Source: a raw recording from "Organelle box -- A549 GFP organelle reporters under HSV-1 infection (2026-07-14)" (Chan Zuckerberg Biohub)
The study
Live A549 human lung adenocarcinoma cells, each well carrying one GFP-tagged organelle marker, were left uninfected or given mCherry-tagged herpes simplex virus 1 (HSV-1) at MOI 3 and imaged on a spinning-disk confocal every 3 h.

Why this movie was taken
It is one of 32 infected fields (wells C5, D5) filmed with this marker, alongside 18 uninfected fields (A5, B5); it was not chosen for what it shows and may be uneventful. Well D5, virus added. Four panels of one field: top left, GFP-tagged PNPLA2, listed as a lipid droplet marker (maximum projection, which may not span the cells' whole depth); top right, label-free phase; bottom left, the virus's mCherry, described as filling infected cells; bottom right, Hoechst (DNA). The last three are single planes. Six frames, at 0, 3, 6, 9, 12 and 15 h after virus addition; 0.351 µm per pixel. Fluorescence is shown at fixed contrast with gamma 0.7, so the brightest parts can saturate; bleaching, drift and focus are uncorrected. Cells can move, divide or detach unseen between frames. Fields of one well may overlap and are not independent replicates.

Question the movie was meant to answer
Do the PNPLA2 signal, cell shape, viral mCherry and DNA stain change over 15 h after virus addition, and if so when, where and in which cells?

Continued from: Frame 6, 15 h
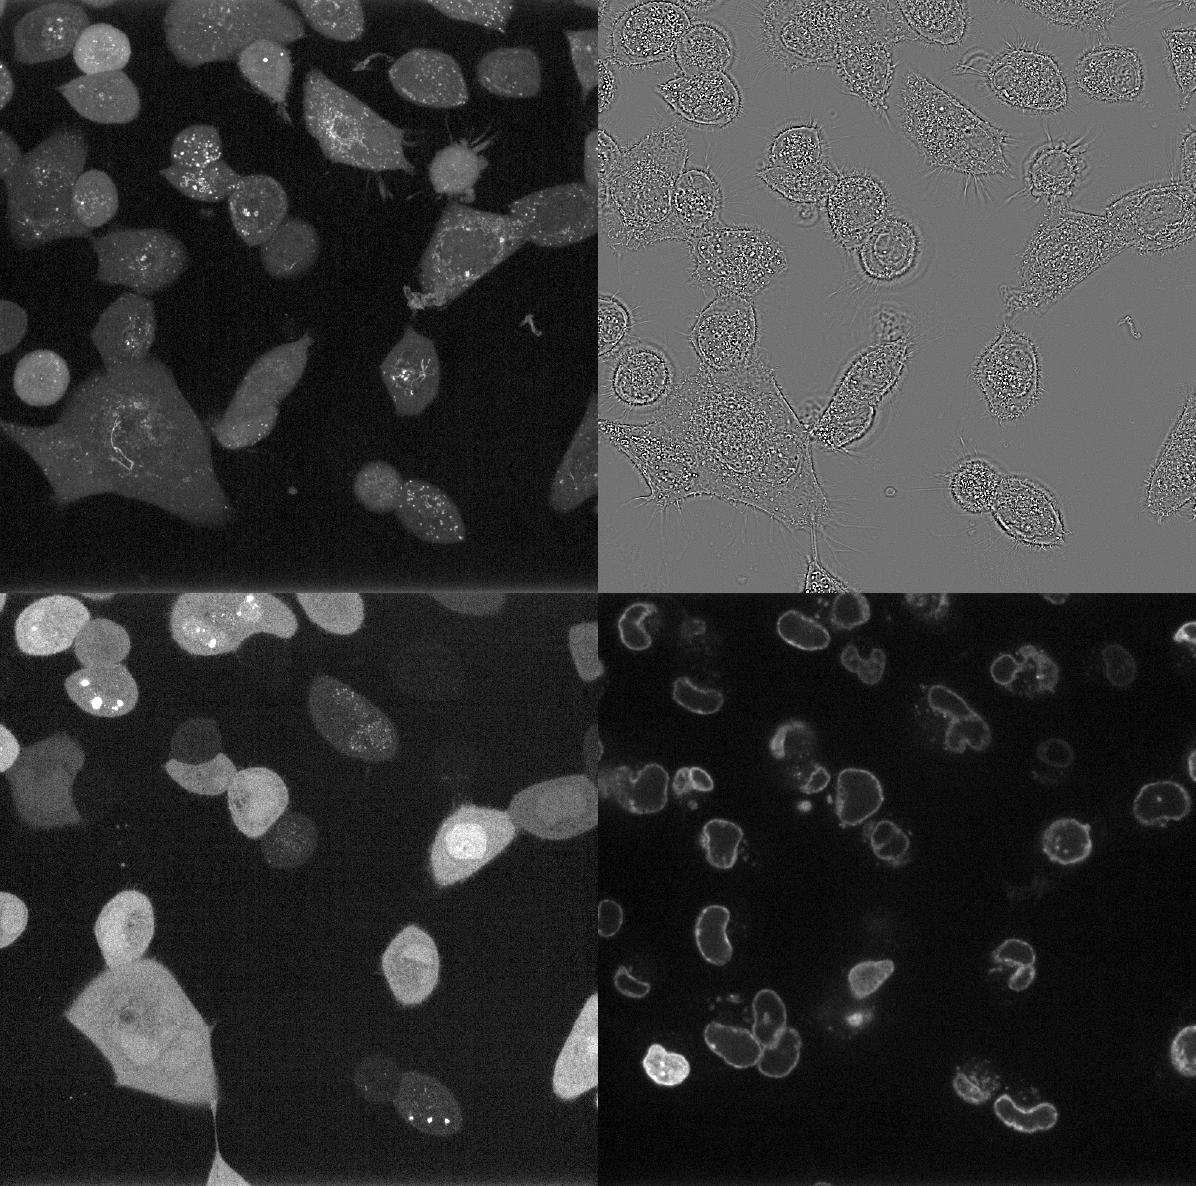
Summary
HSV-1 delivers its genome to the nucleus, where viral gene expression (here also making mCherry) and DNA replication remodel the cell. PNPLA2 releases fatty acids from lipid droplets, and its location may change as infected cells alter their membranes and lipid use.

At 0 h the cells were mostly spread, with PNPLA2 puncta, mostly filled nuclei and no mCherry. At 3 h one cell became faintly positive as its chromatin moved to a rim. By 6 h that cell was much brighter, its PNPLA2 had become a perinuclear network, and about three others were faint. About a dozen cells were positive at 9 h, more by 12 h, and about three quarters by 15 h. Meanwhile cells narrowed or rounded and the sheet opened, cover falling from about 71% to 36% by 12 h. In the first cell mCherry gathered over the nucleus, consistent with a replication compartment. PNPLA2 formed long threads in two positive cells at 9 h, and at 15 h in the multinucleate cell and the first cell's neighbour.

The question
Largely answered for mCherry, DNA and shape. mCherry rises with staggered onset: one cell at 3 h, about four at 6 h, about a dozen at 9 h, most at 15 h. Chromatin moves to the rim from 3 h in the first cell and widely by 9–15 h; about half of the measured nuclei are hollow at 15 h, against at most 3% in two uninfected fields. Some mCherry-negative cells are hollow too, so the change does not need a visible reporter. Cells retract from 3 h, in positive and negative cells alike. Two other infected fields also lost cover, while the uninfected fields closed their gaps, from about 60% to 85–91%, so field-wide retraction goes with infection although single negative cells cannot be assigned. PNPLA2 shifts to networks or threads in only some positive cells, at 6–15 h; others keep puncta. Bright threads recur in another infected field but were not seen in the two uninfected ones. Puncta per cell area thin out in infected and uninfected fields alike, so their loss is not evidence of lipase response.

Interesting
1. PNPLA2 threads appear in two cells at 9 h and are not seen in the cells at those edges at 12 h, then appear in others at 15 h. Lipase may move onto ER or mitochondria, which form elongated networks in HSV-1 infection (PMC7948757), or droplets may align. The pattern is clear, its identity is not. Image a neutral-lipid dye with ER, mitochondrial and microtubule markers every few minutes.

2. Two mCherry-negative cells at the left, one round and one oval, have hollow nuclei at 15 h, the oval one already at 12 h. Chromatin displacement may precede detectable reporter, or reflect stress or focus; uninfected nuclei rarely look like this. In other work it accompanies growth of the replication compartment (PMC6832731). Moderate confidence. Stain for ICP4 and ICP8.

3. The large cell showed two nuclei at 6 h but three at 9 h, when a spindle cell beside it was no longer separate; mCherry later filled it evenly around all three. This fits fusion between 6 and 9 h, though an overlying cell is possible and 3 h sampling makes tracking uncertain. Low to moderate confidence. Image every few minutes with a membrane marker, and mix differently labelled cells.

